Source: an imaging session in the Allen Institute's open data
# Inhibitory cells in the higher visual areas grow more active when a sprinting mouse breaks stride

This mouse hardly stopped for the first half hour. In 69 minutes on a wheel it covered about 1.4 km, running three quarters of the time at a median of 45 cm/s. That allows a comparison between two kinds of running: a smooth sprint with the eyes nearly fixed, and a slow, halting gait full of eye movements.

Parvalbumin (PV) interneurons in primary visual cortex (V1) were about as active in the sprint, or more so. PV cells in three higher visual areas were most active in the halting gait, and they usually surged when the animal blinked and checked its pace, even in front of a black screen. Running also changed what they responded to. In one area, it raised the response to disorderly motion by about a third but gave no such boost to a uniformly moving scene.

## The cells and the experiment

PV cells are mostly fast-spiking basket cells. It is known from other work that they pool excitation from many nearby pyramidal neurons and return inhibition to the cell bodies of those neurons. Their activity therefore reflects both how busy the local circuit is and how much inhibition it is getting.

The mouse, a 139-day-old male, made the calcium indicator GCaMP6s in its PV cells. Four areas were imaged together, each at two depths between 155 and 295 µm, roughly layer 2/3. Counting only once the cells that appeared at both depths, there were 119: 25 in V1, 44 in the anterolateral area (AL), 22 in the rostrolateral area (RL) and 28 in the anteromedial area (AM).

The mouse watched passively. It saw small gratings for 12 minutes, then two minutes each of large gratings, a grey screen and a black screen, and finally 2,024 one-second displays of bright moving dots, separated by half a second of black. The dots filled the screen, or a small central patch, or both, with patch and background moving in different directions. Their coherence, the share of dots travelling together, was 0, 60 or 100%.

The small gratings revealed receptive fields in 113 cells, with responses starting within 0.1 to 0.2 s. The V1 cells looked at the screen's centre, where the patch appeared. AL looked about 30° above it, AM below it, and RL low and towards the nose. Each area is thus represented by a different piece of the visual field.

Activity is given as a percentage of each cell's mean fluorescence over the session, and changes as points on that scale. A dot response is the rise from the level at onset, when the previous response is still fading. Error bars and shading show standard errors.

## Higher areas follow the breaks in a run

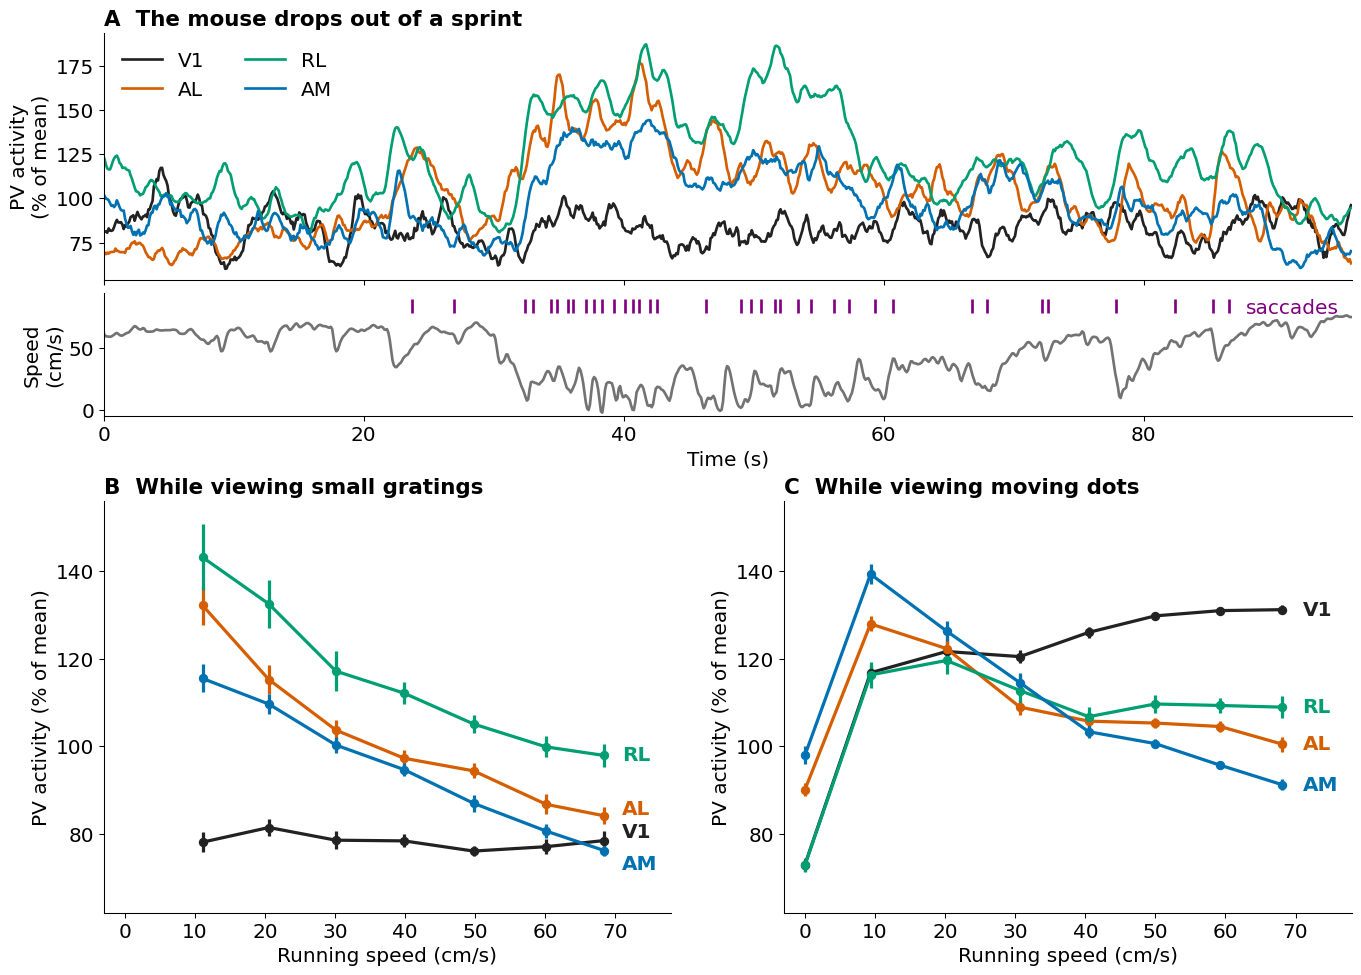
**PV cells outside V1 prefer halting running to sprinting.** During the small gratings, AL cells stood at 119% in slow running (5–25 cm/s) and 88% in a sprint (above 50 cm/s). RL went from 135 to 100%, and AM from 111 to 81%. V1 hardly moved, from 81 to 77%. Of the 94 cells in the higher areas, 66 were significantly more active in slow running and 6 in sprinting. V1 split 8 to 7.

The mouse also rested during the dots, which exposed the whole curve. From rest to slow running to sprinting, AM went 98, 134, 97%, AL 90, 126, 104% and RL 73, 118, 110%. AM's deeper cells were no more active in a sprint than at rest, although its shallower ones gained about 20 points. V1 simply climbed: 73, 119, 131%. RL's preference for slow running was weak during the dots unless its gradual decline over the session was allowed for, and individual cells kept their preferences only loosely between the two stimuli (correlation 0.28).

Arousal, as read from the pupil, does not explain the peak. The pupil was about 9% wider in slow running than in a sprint during the small gratings, and under 2% wider during the dots, but the peak remained at matched pupil sizes. Eye movements told the gaits apart much better, with about 40 saccades a minute in slow running and 2 to 8 in a sprint. During the small gratings each saccade was followed by a rise of about 7 to 10 points in the higher areas and 5 in V1. Saccades accounted for roughly half of the slow-running excess there, but 15% or less during the dots.

Earlier studies of V1 found PV cells excited by locomotion (Pakan and colleagues, 2016), or mixed in sign and dependent on depth (Dipoppa and colleagues, 2018). Here the sign depends on the area and on which speeds are compared. One possible explanation is that the higher areas receive signals about orienting and adjusting posture, which a steady sprint seldom requires.

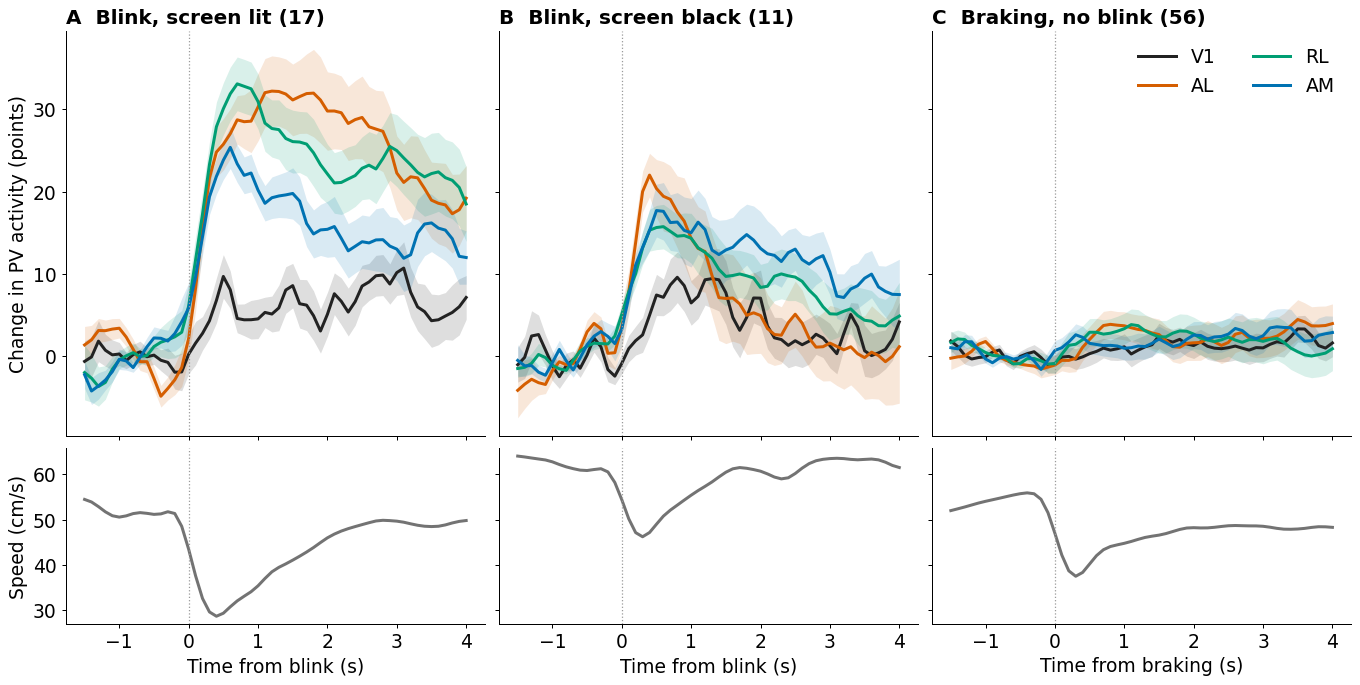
**A blink with a check in pace sets off a surge; braking alone does not.** The running mouse blinked or sharply narrowed its eye 58 times. On 46 of these occasions it also slowed by more than 10 cm/s, and the median drop was 24 cm/s. Over the next second PV activity rose by 18 points in AL, 15 in RL and 16 in AM, against 4.5 in V1. The rise was significant in 78 of the 94 higher-area cells and 9 of the 25 in V1. In the higher areas it reached half its height in 0.2 to 0.3 s and typically stayed above that for two to three seconds. It averaged 26 points on the lit screen before the dots began, as in the figure, and about 10 during the dots.

Slowing down was not the cause. In 56 episodes of braking without a blink or saccade, the mouse lost a median of 18 cm/s and the higher areas gained only 2 to 3 points. Braking as hard as at a blink did little more. Nor was the lit screen necessary. Eleven blinks or partial narrowings in front of the black screen still raised the higher areas by 15 to 17 points, and V1 by 8. A shift of the brain under the microscope is unlikely, since that should brighten some cells and dim others. Both depths brightened in every area, and only two cells dimmed significantly.

The blink probably marks a larger act, such as a flinch or a movement of the face, which was not measured. The thalamic pulvinar is known to carry a non-visual saccade signal to mouse V1 (Miura and Scanziani, 2022). A similar input, or one from motor or somatosensory cortex, could drive these surges. That is a guess, and a black screen is not total darkness.

## Uniform motion is a weaker stimulus

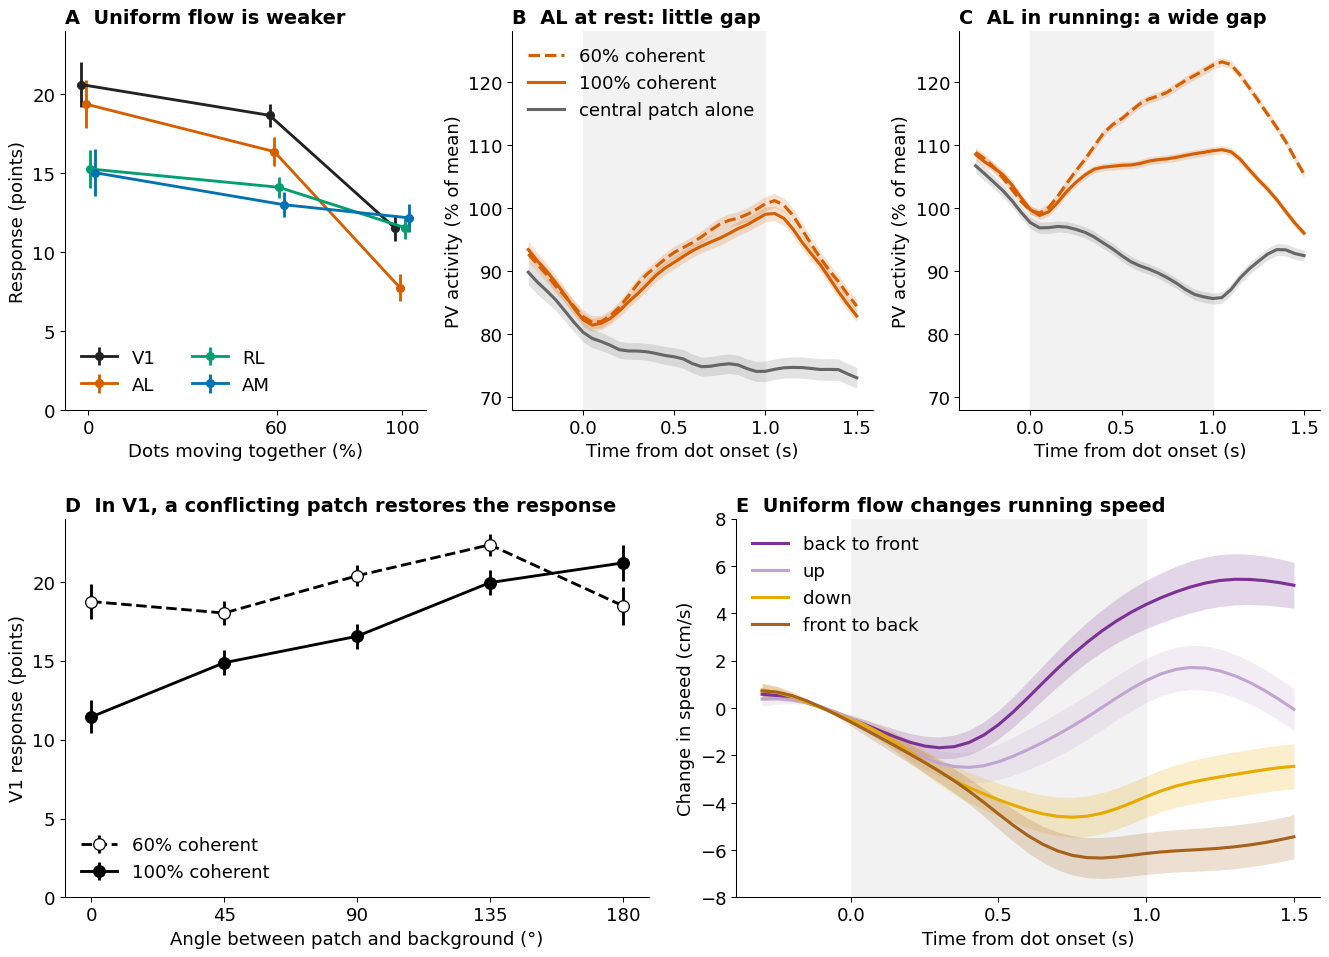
**Most PV cells respond less when all the dots agree, and in AL running magnifies the difference.** Full-screen dots, which also brightened the screen, drove 114 of the 119 cells. But as coherence rose from 0 to 60 to 100%, the response in V1 fell from 20 to 19 to 12 points, and in AL from 19 to 16 to 8. RL and AM both fell more gently, from 15 to 12, in AM not significantly. Across all displays with a moving background, 59 of the 91 cells in V1, AL and RL responded significantly less at 100% than at 60%, and 13 responded more. AM was evenly divided, 9 to 10. These preferences were stable properties of the cells, correlating at 0.95 between alternate trials.

At rest, AL barely distinguished the two backgrounds, giving 13.4 points at 60% coherence and 11.3 at 100%. Above 25 cm/s it gave 17.5 and 6.6. The gap grew fivefold, and it widened in 42 of the 44 cells. RL showed a smaller version, with its gap growing from 0.9 to 4.5 points. In V1 the gap stayed near 4.

The smaller rise does not mean that running silenced AL. Its cells started each display from a higher level, and reached 108% during uniform flow against 96% at rest. The patch alone, which lay away from AL's receptive fields, gives a rough blank for comparison. Measured against it, running raised the response to 60% coherence from 23 to 31 points and left the response to uniform flow near 20. A simple increase in gain cannot do this, because it would enlarge both.

The mouse rested only in the later part of the session, but the AL effect was just as clear within that part, with a gap of 2.0 points at rest and 13.4 in running. It followed speed and not pupil size. It held at both depths and on trials without saccades. It also held for all four main directions, so AL was not merely cancelling the flow that forward running would produce.

The preference for disorder is unexpected. In excitatory populations, activity in all four areas rises with coherence, most strongly in AM and AL (Sit and Goard, 2020). Their stimulus differed and no excitatory cells were recorded here, so the contrast is only suggestive. That study also found coherent motion favoured in the lower visual field. The present cells lean the same way, with higher receptive fields going with weaker responses to uniform flow (rank correlation −0.34), although no area showed this significantly by itself. Some of what looks special about AL may belong to the upper visual field.

Pooling offers a plausible mechanism. Mixed directions recruit many groups of direction-tuned pyramidal cells, uniform flow recruits few, and a PV cell sums them all. The stray dots may also have added flicker. Neither explains why uniform flow misses the boost from running. Somatostatin interneurons might. In V1 they gather input over long distances and inhibit PV cells (Hakim and colleagues, 2018), and running boosts their responses to large stimuli (Dipoppa and colleagues, 2018). Whether they do so in AL is untested here.

**In V1, one conflicting patch restores the whole response.** With fully coherent dots, the V1 cells gave 12 points when everything moved together. As the central patch turned 45, 90, 135 and 180° away from the background, they gave 14, 16, 20 and 20. An opposing patch only an eighth as wide as the dot field was as effective as scrambling the entire screen.

What mattered was the angle between the two motions, over and above either direction. Fourteen of the 25 cells increased significantly with the angle, and none decreased. The trend was present at rest and in running, and was clear by 0.4 s. It almost vanished at 60% coherence, where the response was already near 20 points. AL showed about half of V1's effect, while RL, looking far from the patch, showed none on average.

This resembles release from a surround that suppresses motion matching the centre. One result goes against a simple version of that idea: the patch alone drove V1 far less than the full screen, although it also gave off much less light. Cells whose receptive fields straddle the border could instead be summing two directions, as they may with noisy dots. Either way, PV activity is high where motion disagrees. These cells seem better placed to keep the response to a moving figure in bounds than to silence its background.

**The cells share a favourite direction, and the legs respond to it too.** Among the four main directions, 102 cells had a significant preference. For 58 of them it was front to back, the way the world moves past an animal going forward; an even split would give about 25. This direction won in every area. Tuning was usually shallow, with a median of 19 points for the best direction and 12 for its opposite. Even so, the population identified the direction on 81% of held-out, fully coherent trials, where chance is 25%.

Although nothing it did affected the screen, the mouse answered the dots. Fully coherent front-to-back flow slowed it by 6.2 cm/s, and back-to-front flow sped it up by 4.0 cm/s, from a mean of 45. The two diverged about 0.4 s after the dots appeared. Downward flow also slowed it, by 3.9 cm/s. At 60% coherence these changes were all under 2 cm/s. The eyes drifted with the dots as well.

This looks like a reflex that steadies optic flow, though with a screen on one side it could be an attempted turn. It does not create the neural preference: on trials when the mouse stood still, 52 of 74 tuned cells favoured front-to-back motion. The PV cells probably inherit a bias shared by the neurons they pool. Nothing here shows that they control the reflex, and raising coherence moved the legs more while driving the PV population less.

## Gratings, blank screens and exceptional cells

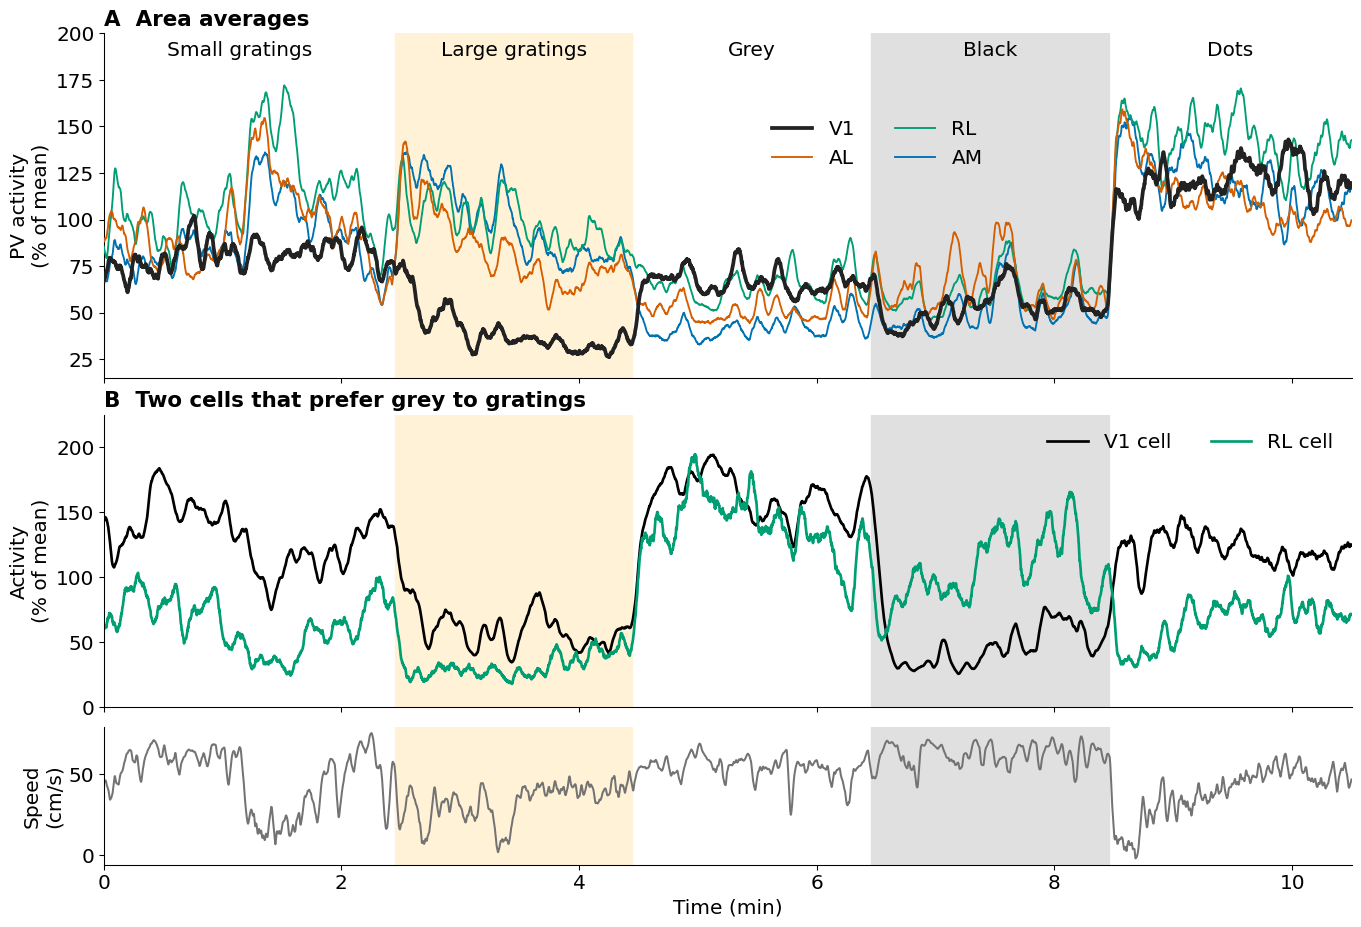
**Large gratings push V1's PV cells below their level on a blank screen.** Comparing only periods of brisk running, V1 stood at 129% during dots, 67% on grey, 53% on black and just 38% during large gratings. Twenty of its 25 cells were less active with the gratings than with grey. The higher areas did the reverse at the same moment, with 78 of 94 cells more active. The V1 drop was mainly in the deeper cells, which fell from 79 to 40%, while the shallower ones went from 41 to 33%.

The suppression built over about half a minute and lifted within ten seconds of the last grating, which argues against bleaching or slow drift. Gratings of the same contrast, spacing and speed excited these cells when shown as small patches. Surround suppression may contribute, but it acts within a fraction of a second, so the slow build suggests adaptation. There was only one such block, however, so the time course is a single observation.

**The population is densely active, with a few striking exceptions.** On a typical full-screen dot trial, 72% of the cells rose. The median cell's sparseness across dot displays was 0.25, on a scale where 0 means equal responses to all and 1 means a response to only one. Activity mostly waxed and waned continuously, and distinct events as large as a cell's usual level came about once a minute. Trial-to-trial fluctuations were modestly shared, correlating at 0.13 between cells imaged in the same plane and 0.06 between areas.

Nine cells, six of them in V1, were more than twice as active on grey as during large gratings. The figure shows two. One in V1 stood at 163% on grey, 62% during large gratings and 46% on black, so it seemed to need light without a large grating. One in RL stood at 141% on grey and 35% during large gratings, but stayed at 108% on black. These two were exceptionally bright, but most of the nine were not, so an excess of indicator is an unlikely cause.

Another RL cell behaved more like a pyramidal neuron. It produced 101 large bursts, typically 1.6 s wide and five times its usual level. It answered fully coherent dots moving down and backward with 108 points, and dots moving up and backward with no rise at all, in both halves of the experiment. Its outline was elongated, and it may be a thick dendrite or a labelled cell of another class.

## What this suggests

In this animal, PV activity in V1 mainly reported whether the mouse was moving and how varied the image was at one spot. In AL, RL and AM it also reported how the mouse was moving, falling during a smooth sprint and rising with hesitations, saccades and blinks. One guess unites the results: PV inhibition relaxes when both scene and movement are uniform, and returns when either is disrupted.

The evidence is one session in one mouse, with one small field per area. Single cells brightened or faded, typically by a third, over the course of the dots, so their levels are best compared close in time. Calcium is a slow stand-in for spikes, and the inhibition that pyramidal cells actually received was not measured. Recording pyramidal and somatostatin cells in AL during the same displays would show whether running adds excitation only for disorderly motion, or adds it for both and cancels it with inhibition during uniform flow.

